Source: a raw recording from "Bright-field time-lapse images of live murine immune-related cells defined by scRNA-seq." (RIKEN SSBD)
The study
The depositors filmed single live mouse cells, then isolated each with an automated cell picker and assigned its type by single-cell RNA sequencing. One set covers three cell lines (T cell, leukemia, hematopoietic progenitor); another covers primary blood T and B cells.

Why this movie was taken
It is one of many recordings in a collection pairing live images with sequencing-defined cell type, and was not chosen for a particular event. It is centred on one leukemia line cell, imaged in a mixture of the three lines (inferred from the file name). Greyscale transmitted light, one focal plane, 20x objective, no fluorescent marker; brightness is optical contrast and depends on focus. 30 frames, 1 min apart, 0 to 29 min. The field is 32 x 32 µm, enlarged 4x from 100 x 100 px (0.08 µm per pixel as shown), with fixed contrast and no frames dropped or averaged. The crop appears re-centred on the cell in each frame, so travel cannot be read and surroundings may shift. Any other cell in view is of unknown type. No treatment, stimulus or control is recorded; medium, temperature and substrate are unknown.

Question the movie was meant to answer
No specific question is recorded; what can be seen of this cell's shape, outline and internal texture over 29 min, and does any of it change?

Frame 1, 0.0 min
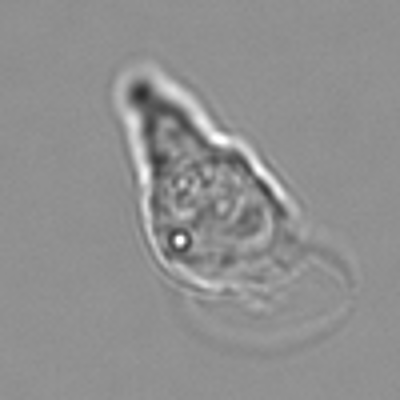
This single mouse leukemia cell is strongly polarised and probably attached, with a thin sheet spread at one end and a thick, tapering tail at the other, about 25 µm from end to end. The sheet is almost as featureless as the medium and bounded by a faint curved rim, as expected of a lamellipodium: a flat, organelle-poor layer that, in other crawling leukocytes, is pushed out by branched actin polymerisation. The opposite end narrows to a dark tip with a bright halo, so it is thicker and probably rounded up off the substrate, like a uropod, which actomyosin contraction normally squeezes and pulls forward.

Between them, the cell body holds granular cytoplasm, probably vesicles and mitochondria. A curved contour toward the sheet may be part of the nuclear envelope, but without a label the nucleus is uncertain. One highly refractile sphere beside the cell margin is probably a lipid droplet, though a vacuole or ingested particle would look similar.

The intact outline and structured interior suggest a living cell. This shape suggests crawling sheet-first, but one frame cannot show that, and re-centring hides travel. The recording can test whether the sheet, tail and organelles keep this arrangement over 29 minutes without any recorded stimulus.

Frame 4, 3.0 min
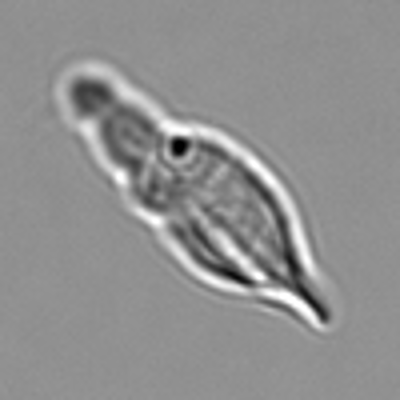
The cell has lost its spread leading sheet and become a ridged spindle, so its polarity persists but its front does not. The sheet is still broad at 1 min, shrinks to a small lobe by 2 min, and by 3 min only a narrow, pointed process remains. The cell is about a fifth longer than at 2 min, though, so its front was not simply pulled back in. The sheet more probably lifted and folded edge-on, which would also give the new lengthwise ridges in the body. In neutrophil-like cells, thin actin sheets can stand free of any surface (PMC5614560), so folding need not mean that adhesions failed. Stalled branched actin assembly, with the point as a last attached strand, would look similar.

The opposite end has become a knobbed tail with constrictions, suggesting local cortical squeezing. The refractile sphere now lies against the opposite flank, near the tail's base, and its centre switched from bright to dark between 1 and 2 min. It therefore probably changed height relative to focus, either as an organelle moving through thickening cytoplasm or because the loosened cell rolled. This weakens the idea of steady sheet-first crawling.

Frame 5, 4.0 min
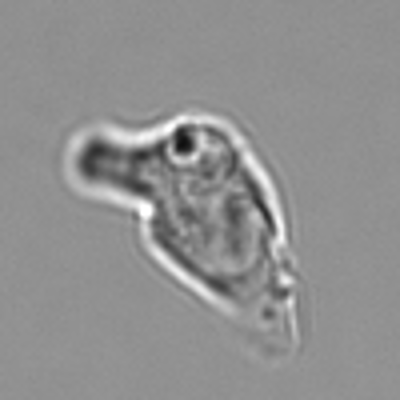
The cell has rebuilt a thin front at the end that had narrowed to a point, so the loss of its sheet was brief and its polarity axis survived. A pale, faint-edged lobe now extends there, with small dense spots and a beaded ruffle along one margin. Renewed branched actin assembly probably drove this spreading within a minute, although a folded sheet flattening back down would look similar. The loss of the body's lengthwise ridges fits unfolding or relaxed tension along the cell.

The cell has also shortened by about 15%, and its knobbed tail has become one smooth, blunt cylinder bent sharply from the body. Actomyosin contraction probably drew the rear in, with a sharp notch marking the tail's base. The refractile sphere stays dark beside that base, giving no sign of further rolling. A smooth oval contour behind the sheet may be the nucleus. Sheet-first crawling is plausible again, perhaps in extend-and-retract cycles, but travel remains unreadable.

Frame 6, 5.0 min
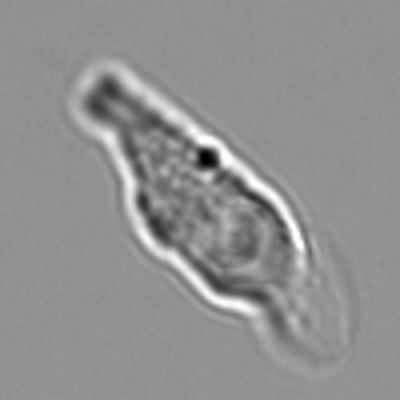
The cell has consolidated its front and re-aligned its body, so the lobe rebuilt at 4 min was the start of a sustained protrusion. That lobe is now a broader, rounded sheet with a smooth, faint rim that reaches back along one flank, and the beaded ruffle has gone. Continued branched actin assembly probably spread it, perhaps with new adhesions holding it flat.

The tail has swung into line with the body, its sharp basal notch has opened into a gradual taper, and the whole cell is about a quarter longer. A front pulling against a rear that is still attached would stretch and straighten the cell this way, though relaxed contraction at the tail's base could also contribute. The rear therefore did not keep shortening.

The smooth oval contour persists just behind the sheet, with granular cytoplasm between it and the tail. This strengthens the case for a nucleus, which crawling leukocytes often carry forward. The dark sphere remains against the same flank, arguing against a large roll.

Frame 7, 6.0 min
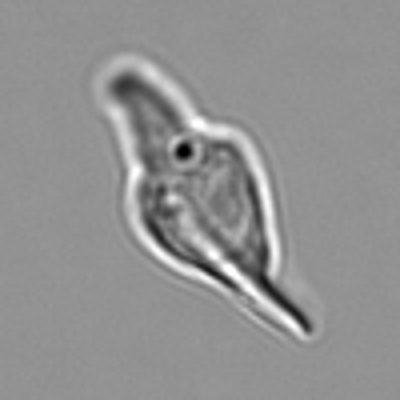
The cell has lost its spread front again, so the sheet that I called sustained at 5 min lasted only briefly. Its place is taken by a stiff-looking, pointed blade, with only a faint remnant of thin membrane beside it. The blade continues as a sharp ridge deep into the body, which a sheet simply withdrawn to a strand would not readily explain. The sheet has therefore probably detached and folded or tilted edge-on, as may have happened at 3 min, with cortical tension or actin bundling holding the crease straight.

The cell is more than a tenth shorter, and its body bulges beyond a narrowed tail base, suggesting contraction after the front lost its grip. The refractile sphere has moved inward from the flank, while the probable nucleus looks narrower and lies beside the ridge, toward that same flank. A partial roll or internal shear could do both, weakening my case against rolling. Front formation and collapse now look repeated, though not yet regular.

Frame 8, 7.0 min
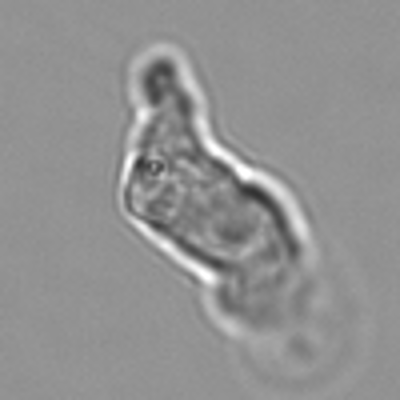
The cell shows a broad, thin front again, a second recovery within a minute of collapse. A pale, round-edged lobe about 13 µm wide fans out where the blade was, and the ridge running into the body has vanished. That ridge loss favours a sheet swinging back face-on over one rebuilt entirely from new actin, although branched actin assembly probably also extended it. The lobe is more blurred than the sheets at 0 and 5 min while the flank near the tail stays sharp, so the front probably lies at a different height and may not be flat on the substrate.

The refractile sphere supports a roll about the long axis: it has crossed to the other flank, and its dark centre is now a small ring around a bright point, so its height relative to focus probably changed too. An equivalent change of flank and contrast accompanied the collapse by 3 min, so some apparent front losses may be one sheet seen edge-on, not true retraction. Organelle movement remains possible.

The probable nucleus is again a rounded contour behind the sheet, while the tail has narrowed below a knobbed tip, suggesting local cortical contraction. The cell is roughly 15% longer.

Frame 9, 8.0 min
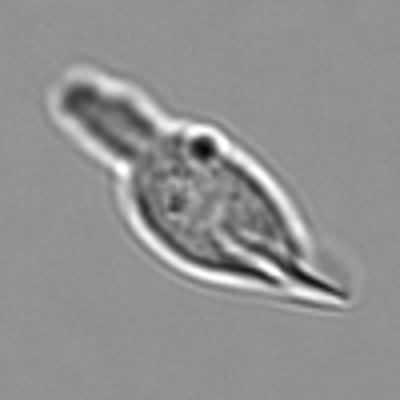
The cell has lost its broad front for a third time, and the roll suggested at 7 min now looks more likely. The fan has become a pointed blade continuous with a sharp ridge into the body, leaving only a trace of thin membrane alongside. At the same time the refractile sphere has recrossed the body to the opposite flank, turned solidly dark, and sits where the outline bulges around it. A turn about the long axis would explain both, showing the sheet edge-on or folded. The match is imperfect, though: at 4 and 5 min a broad front coexisted with a dark sphere on this same flank, so real retraction or folding, with separate organelle movement, remains possible.

Total length has barely changed, arguing against wholesale collapse. The tail is now a thicker, straighter cylinder with a notched base, probably reshaped by cortical contraction and cytoplasm pushed into it. The rounded contour I called the probable nucleus is no longer distinct, which fits a changed orientation or focus.

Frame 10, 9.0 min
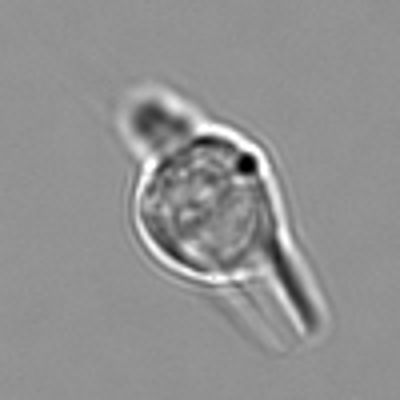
The cell body has rounded into a ball about 11 µm across, probably because its actomyosin cortex tightened while its grip on the substrate weakened. The whole cell is about 15% shorter. The tail has roughly halved in length to a blunt, blurred knob, so its contents were probably squeezed back into the body, although part of the shortening could be the tail tilting out of focus. A very faint streak now lies beyond the knob, possibly a trailing membrane strand.

The front survives as a narrow projection reaching some 7 µm from the ball: a thick, straight rod along one side with thin, finely lined membrane beside it. This fits a sheet partly unfolded but still curled or edge-on along one margin, and the ridge inside the body has gone. Two separate protrusions would look similar.

The refractile sphere stays dark on the same flank, shifted toward the front of the body, so this partial reopening did not need the flank switch I linked to rolling. A rounded contour just behind the front, probably the nucleus, is distinct again.

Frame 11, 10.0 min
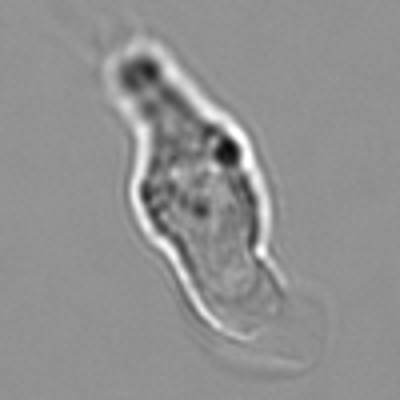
The cell has gone from a ball back to a stretched, crawling shape, with its body contents now moving into the front. It is about a fifth longer. The thick rod has gone, and a rounded sheet with a very faint rim extends a few micrometres beyond the thicker cytoplasm. The curled margin probably flattened and regained grip, helped by branched actin assembly.

Smooth cytoplasm has advanced behind this sheet through a narrowing, notched on one flank. It carries a rounded contour, probably the nuclear front, now in an elongated lobe, while granules stay further back. Rear cortical contraction could push it, or front adhesion could pull it.

The tail's base has widened into a continuous taper, so contents probably flowed back into it as tension there relaxed. Faint streaks beyond its tip may be retraction fibres, which would support sheet-first travel, but they could be optical.

The refractile sphere stays on the same flank, still about 9 µm from the tail tip while the front stretched away from it, so reopening again needed no flank switch; rolling cannot explain every front cycle.

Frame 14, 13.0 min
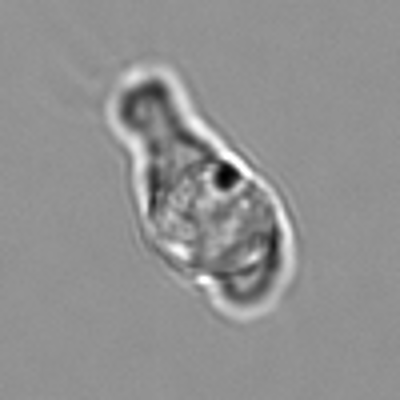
The cell spread its most symmetrical front yet, then lost it within a minute, and now holds a thick stub in its place. At 11 min a fan some 14 µm wide capped the body, with the probable nucleus close behind. By 12 min only crumpled membrane and a small bud remained, a doubled margin lined one flank, and the cell had shortened by about a quarter. The refractile sphere stayed dark on the same flank, so rolling is unlikely here. Lost adhesion followed by actomyosin contraction, with the sheet crumpling or folding back, fits better.

By 13 min the front is a smooth, blunt lobe with a tail-like halo, so it is thick rather than spread. Cortical pressure may have inflated it like a bleb, or it may be a sheet not yet flattened.

A rounded contour now encloses much of the granular interior; it could be the recoiled nucleus or the body's own margin. The tail stays knobbed, and streaks persist beyond it, slightly favouring retraction fibres.

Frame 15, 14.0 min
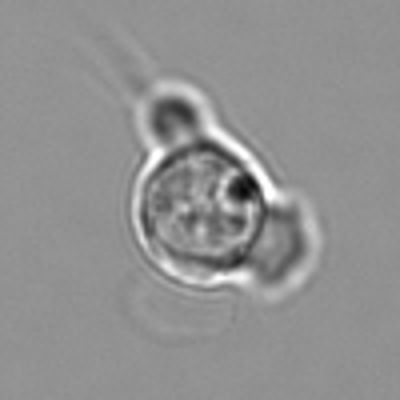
The cell has rounded its body into a ball about 10 µm across while apparently putting out two different front protrusions. The tail has roughly halved to a round knob, so cortical contraction probably squeezed its contents into the body, as at 9 min. The streaks behind it are clearer and converge on the knob, strengthening the case for retraction fibres left by a withdrawing rear.

The stub from 13 min is now a broader, angular, blurred lobe, pale inside. It probably lifted or tilted off the substrate rather than flattening. Beside it, a very faint curved rim extends some 4 µm from the body, resembling the earlier thin sheets. This may be new branched-actin spreading at a fresh site, or part of the old sheet unfolding.

The round contour now nearly coincides with the body's edge and the dark sphere lies against it. This favours the body margin over my recoiled nucleus, although a large nucleus beneath the sphere could look similar.

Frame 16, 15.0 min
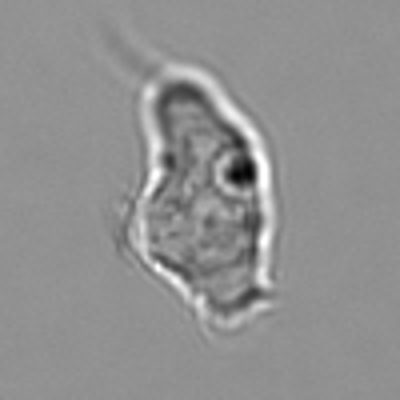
The cell has relaxed from a ball into a stretched body, and the constriction that set its tail apart has opened. The round knob now merges into a broad, blunt rear, so cortical tension at the neck probably dropped and cytoplasm flowed back, as at 10 min. A single curved streak still trails from the rear tip, fitting a retraction fibre.

The two protrusions did not both persist. The angular lobe and faint curved rim have given way to one short, ragged-edged front filled with smooth cytoplasm, while a thin fold clings to the neighbouring flank. The rim was therefore probably a fleeting sheet that was drawn in or folded, and the body may have pushed into the lobe's base. Within one minute, merging and replacement look alike.

The round contour disappeared with the ball, further favouring the body margin over a nucleus. A fainter arc behind the front could be the nuclear edge. The sphere stays dark on the same flank, giving no sign of a large roll.

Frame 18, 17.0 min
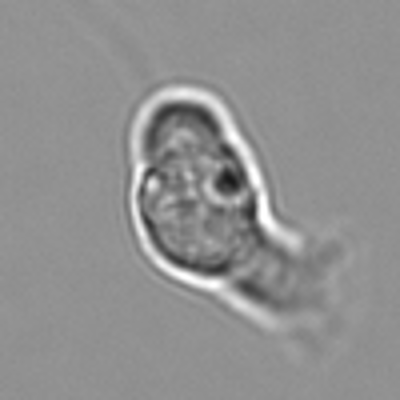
The cell has pushed out a new front at an angle to its old axis, roughly 45° off, after a brief squeeze at the rear. The relaxed tail seen at 15 min did not last: by 16 min its neck had tightened around a granular knob, while the front stayed short. By 17 min the neck had eased to a shallow notch, and a thick lobe some 7 µm wide had grown from one side of the old front. Rear contraction before protrusion fits pressure driving cytoplasm forward, with branched actin probably shaping the edge. The lobe's frayed, blurred tip suggests ruffling membrane lifted off the substrate, so this need not be an adherent crawling front.

The thin fold on the opposite flank has disappeared, leaving a smooth, rounded margin, so spare membrane there was probably drawn in. The streaks behind the tail have faded, perhaps because retraction fibres detached or left focus. The sphere remains on the same flank, arguing against a large roll and favouring a true turn of the front.

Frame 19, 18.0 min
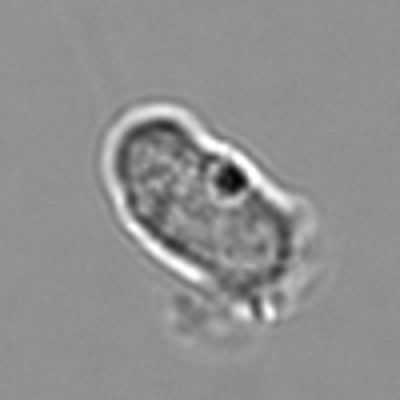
The cell has committed to the turn begun at 17 min: its body and tail have swung into line with the new front, and its contents have moved into the lobe. The bent shape is now a nearly straight oval about 10 µm wide, with the tail's notch gone from one flank and only a shallow waist left beside the sphere. Relaxed tension at the neck, with traction from the front or pressure from behind, could produce this.

A smooth, rounded region, probably the nucleus, fills the front of the body, while coarser granules occupy the former tail. The frayed lobe has given way to very faint, thin membrane on both sides of a sharp fold. This is probably one creased lamellipodium re-spreading, though two separate sheets would look similar. I doubted at 17 min that the lobe was a crawling front; the body's realignment now makes that more plausible, although travel remains hidden. The sphere keeps its flank and dark centre, giving no sign of a large roll.

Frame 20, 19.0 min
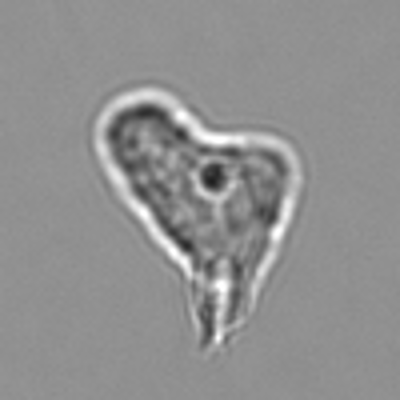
The cell has gathered its spread front into a pleated, tapering bundle, and its body has bent again. The thin membrane that lay on both sides of the fold at 18 min now runs as several narrow pleats about 7 µm long. Lost adhesion along the sheet's sides, with cortical tension drawing it toward a few remaining attachments, would explain this, although a sheet lifted edge-on would look similar.

The front now points roughly 40° away from the tail's axis, so the commitment to a straight alignment that I described at 18 min was short-lived. The flank beside the sphere bulges into a broad shoulder, probably cytoplasm displaced as the front narrowed, and fine lines run from it toward the pleats, as if the surface were under tension.

The sphere has moved 1–2 µm inward from that flank, and a faint ridge links it to the front, much as at 6 min; a partial roll is possible again. The probable nucleus is no longer distinct.

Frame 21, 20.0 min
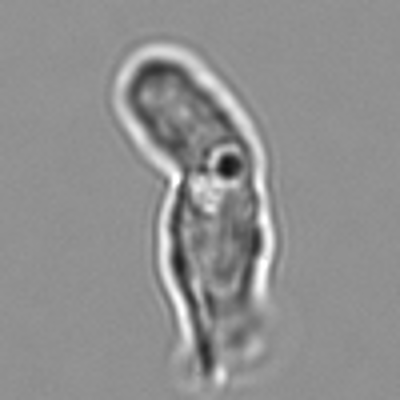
The cell has stretched by roughly a quarter, turning from a broad-shouldered wedge into a slim, bent tube about 8 µm wide. The shoulder has vanished while the region ahead of the sphere has lengthened, so its cytoplasm was probably redistributed toward the front. Cortical contraction around the flanks could drive this, or traction from a front that still grips.

A smooth, elongated region with a U-shaped forward edge now lies behind the front, probably the nucleus squeezed lengthwise. Bright granules cluster behind it at the bend, perhaps vesicles crowded there by the narrowing, although a focus change could make them stand out.

The pleats have been replaced by one long crease and a blurred, ruffled lobe with faint membrane beside it. The front has probably partly unfolded but remains lifted, without a clear flat sheet.

The dark sphere is nearer its usual flank than at 19 min but still about 1 µm further in than at 18 min, even though the body has narrowed. The flank's bulge therefore explains only part of its inward shift; a small roll or organelle movement remains possible.

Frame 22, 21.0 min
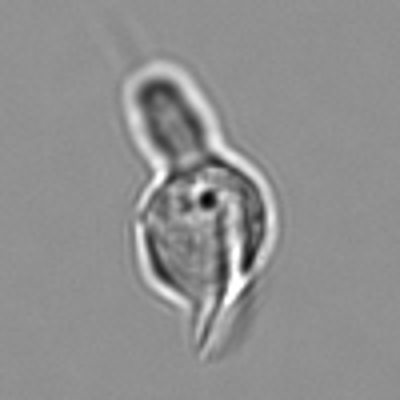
The cell has squeezed its rear and swollen its body, a contraction like those at 9 and 14 min. The tail has shortened by about a quarter and slimmed, its base is pinched into a neck crossed by a curved boundary, and the body has widened from roughly 8 to 11 µm. Rear cortical contraction probably drove cytoplasm forward, and the bright granules that crowded the bend have dispersed. Two faint streaks again trail from the tail tip; their return as the tail shortens supports retraction fibres, though defocus remains possible.

The front has lost its ruffled lobe and is now a pointed blade, its sharp ridge running deep into the body and a faint membrane beside it. This repeats the folded or edge-on state of 6 and 8 min, probably after lost adhesion. The dark sphere has moved further inward from its flank, as at 6 min, so a partial roll is again possible, although the widening body could have carried it. The U-shaped contour is gone, leaving the nucleus uncertain.

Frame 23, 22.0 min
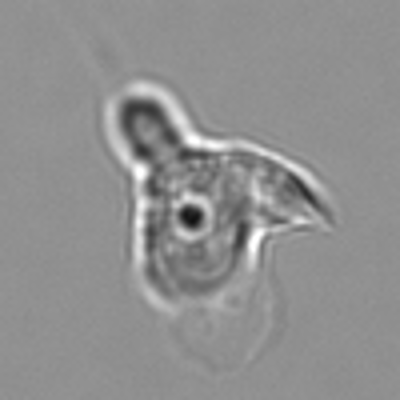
The cell has reopened a flat front and, within the same minute, pushed or stretched its body sideways into a second, pointed projection. The blade and its ridge have gone. A very faint, smooth-rimmed sheet now reaches about 6 µm beyond the body, while the side projection is a thick, sharp wedge of similar length with granular cytoplasm in its base. The crease probably unfolded, with one part flattening into the sheet and the adjoining flank swinging outward; branched actin may have helped. The wedge's straight margins and sharp tip suggest membrane under tension at an attachment, though a new lateral protrusion would look similar.

The tail has shortened by roughly another quarter, and the boundary across its neck is no longer distinct, so contraction probably continued to empty it forward. Faint streaks still trail behind it.

Nested U-shaped contours behind the sheet again suggest the nucleus. The sphere has moved forward and now shows a larger dark centre in a complete bright ring. Its height therefore probably changed, making a partial roll possible alongside the unfolding.

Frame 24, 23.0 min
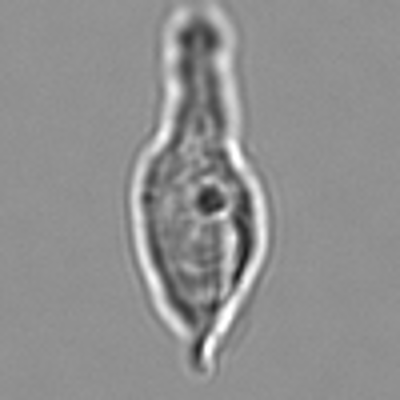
The cell has withdrawn or folded both front projections and stretched into a slender, straight spindle, so neither the flat sheet nor the side wedge lasted a minute. All that remains ahead of the body is a twisted tip about 3 µm long, continuous with a sharp ridge that runs back along the wedge's former flank to the sphere. The wedge probably lost its hold and folded against the body as the sheet creased with it, as in the earlier blade states; actomyosin tension could then straighten both flanks.

The tail has lengthened by roughly half and its neck has opened into a taper, so cytoplasm probably flowed back as rear tension eased. The rear emptying I described at 22 min was therefore reversible, and some of it may have been tilt.

The sphere has moved just past the midline toward the ridged flank. A partial roll would explain this together with an edge-on front, though the folding flank could have displaced it. The nested nuclear contours have faded to a weak arc.

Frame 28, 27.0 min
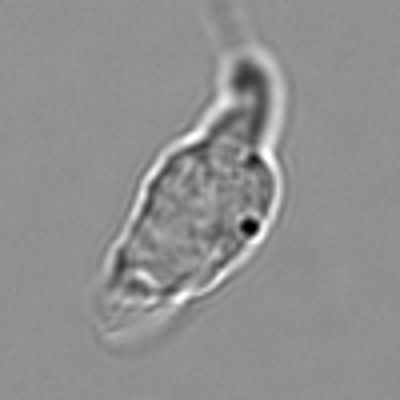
The cell has reopened its front, turned its body toward it, and then partly drawn the sheet back. By 24 min the folded tip had become a faint, round-rimmed sheet with crumpled membrane at its base, while the tail shrank to a knob behind a neck. The sheet was broadest at 25 min, about 12 µm across, and the body swung roughly 40° while the tail tip kept nearly its old direction. A gripping front pulling against a held rear would bend the cell this way. By 26 min only a narrow strip of sheet remained and the body had swollen; it is now slimmer, with a short, pleated front, probably from weakened adhesion and cortical tension.

The blurred strand behind the tail strengthens the case for retraction fibres or a membrane tether. A round contour at 24–25 min fits the nucleus, but it is lost in coarse granularity by 26 min. Between 23 and 26 min the sphere moved step by step from the midline back to the flank it had held from 8 to 18 min, growing compact and dark, so gradual rolling back or organelle transport fits better than one abrupt flip.

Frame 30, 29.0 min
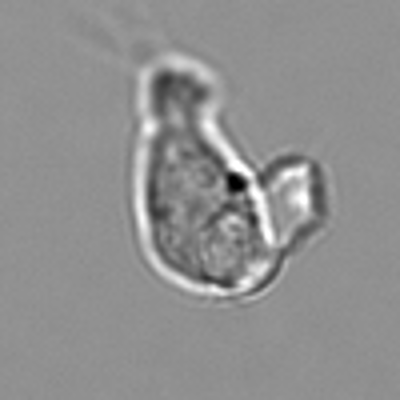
The cell has swung its front toward the sphere's flank, then let it collapse sideways as the body rounded up. At 28 min, smooth cytoplasm filled a broad lobe whose bright fold bordered a faint sheet, with a round contour, probably the nucleus, just behind. A shoulder bulged on the opposite flank, fitting cytoplasm pushed toward the new front.

By 29 min that lobe has gone. The cell is about 30% shorter, and a 5 × 8 µm angular flap projects from the sphere's flank. Its dark rim and bright interior reverse the body's contrast, so it is probably lifted membrane, perhaps the detached front folded aside by contraction; a new protrusion or bleb would look similar. The sphere keeps its flank, giving no sign of a large roll.

Streaks now splay from the blunt tail, favouring retraction fibres. Across 29 minutes the cell kept the same rear pole, although its tail merged into a blunt body end around 18 min, while its front repeatedly formed, folded and turned, without a clear period; net travel remains unreadable.

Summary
This leukemia cell stayed polarised for 29 minutes, with a thick rear at one end and an unstable front at the other. The front spread as a thin sheet (0–1, 5, 7, 10–11, 22 and 24–25 min), probably through branched actin assembly, but repeatedly became a blade, crumpled membrane, pleats or a lifted flap (3, 6, 8, 12, 19, 21, 23 and 29 min), often within a minute. From 12 to 21 min no broad flat sheet formed. Ridges running into the body, and a cell that was longer rather than shorter at 3 min, suggest that some collapses were folding or tilting rather than retraction.

The rear changed too. Its neck tightened as the body rounded (9 and 14 min), then reopened as the cell lengthened (10 and 15 min), consistent with actomyosin moving cytoplasm between tail and body. The front turned at 17 min, the body bent at 20 and 25 min, and a flap lay to one side at 29 min. In other leukocytes, front protrusion and rear contraction together drive crawling. Here the shape suggests that system, but re-centring hides whether the cell advanced.

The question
The movie answers the descriptive question clearly for outline, but only partly for internal texture. The cell changed from sheet-fronted wedge (0 min) to fan-fronted body (7 min), ball with knobbed tail (14 min), slim bent tube (20 min) and rounded body with a flap (29 min). The rear pole persisted, though the tail merged into a blunt end around 18 min, and front changes showed no clear period at one-minute sampling.

Granules rearranged, notably clustering at the bend at 20 min. The refractile sphere was bright at 0 min, ringed at 7 min and dark at 14, 20 and 29 min. It held one flank from 8 to 18 min, drifted to the midline by 19–23 min and was back on that flank by 26 min. One focal plane cannot separate organelle movement, rolling and focus, and the nucleus remains uncertain. Mechanisms and travel are not answered. Nor is leukemia-specific behaviour: three other cells of this line in the collection were mostly rounded, without such a sheet, one of them blebbing.

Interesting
1. The front failed repeatedly while the rear kept its identity. Weak adhesion may limit the front more than actin assembly does, or the front may never have been attached: neutrophil-like HL-60 cells build free-standing, Arp2/3-dependent sheets that need no surface and can interleave (PMC5614560), and such a sheet seen edge-on would look like the blades here. The contrast between the ends is clear, but the cause is uncertain. Interference reflection imaging with an F-actin reporter, on substrates with graded integrin ligand, could separate detachment, retraction and free-standing sheets. Arp2/3 inhibition alone would be ambiguous, because it also reduced HL-60 adhesion to fibronectin in that study.

2. The tail seemed to exchange contents with the body as its neck closed and reopened, perhaps acting as a contractile reservoir. I am moderately confident in the shape changes, less so in flow, since tilt can mimic shortening. Volumetric imaging with a myosin II reporter, with and without blebbistatin, would test this. The same imaging with a membrane dye could show whether the streaks at 14 and 29 min are retraction fibres.

3. The sphere's changes in contrast and flank could report organelle transport or partial rolling. The changes are clear; its identity as a lipid droplet is a guess. A neutral-lipid dye, nuclear label and fast z-stacks would distinguish these.

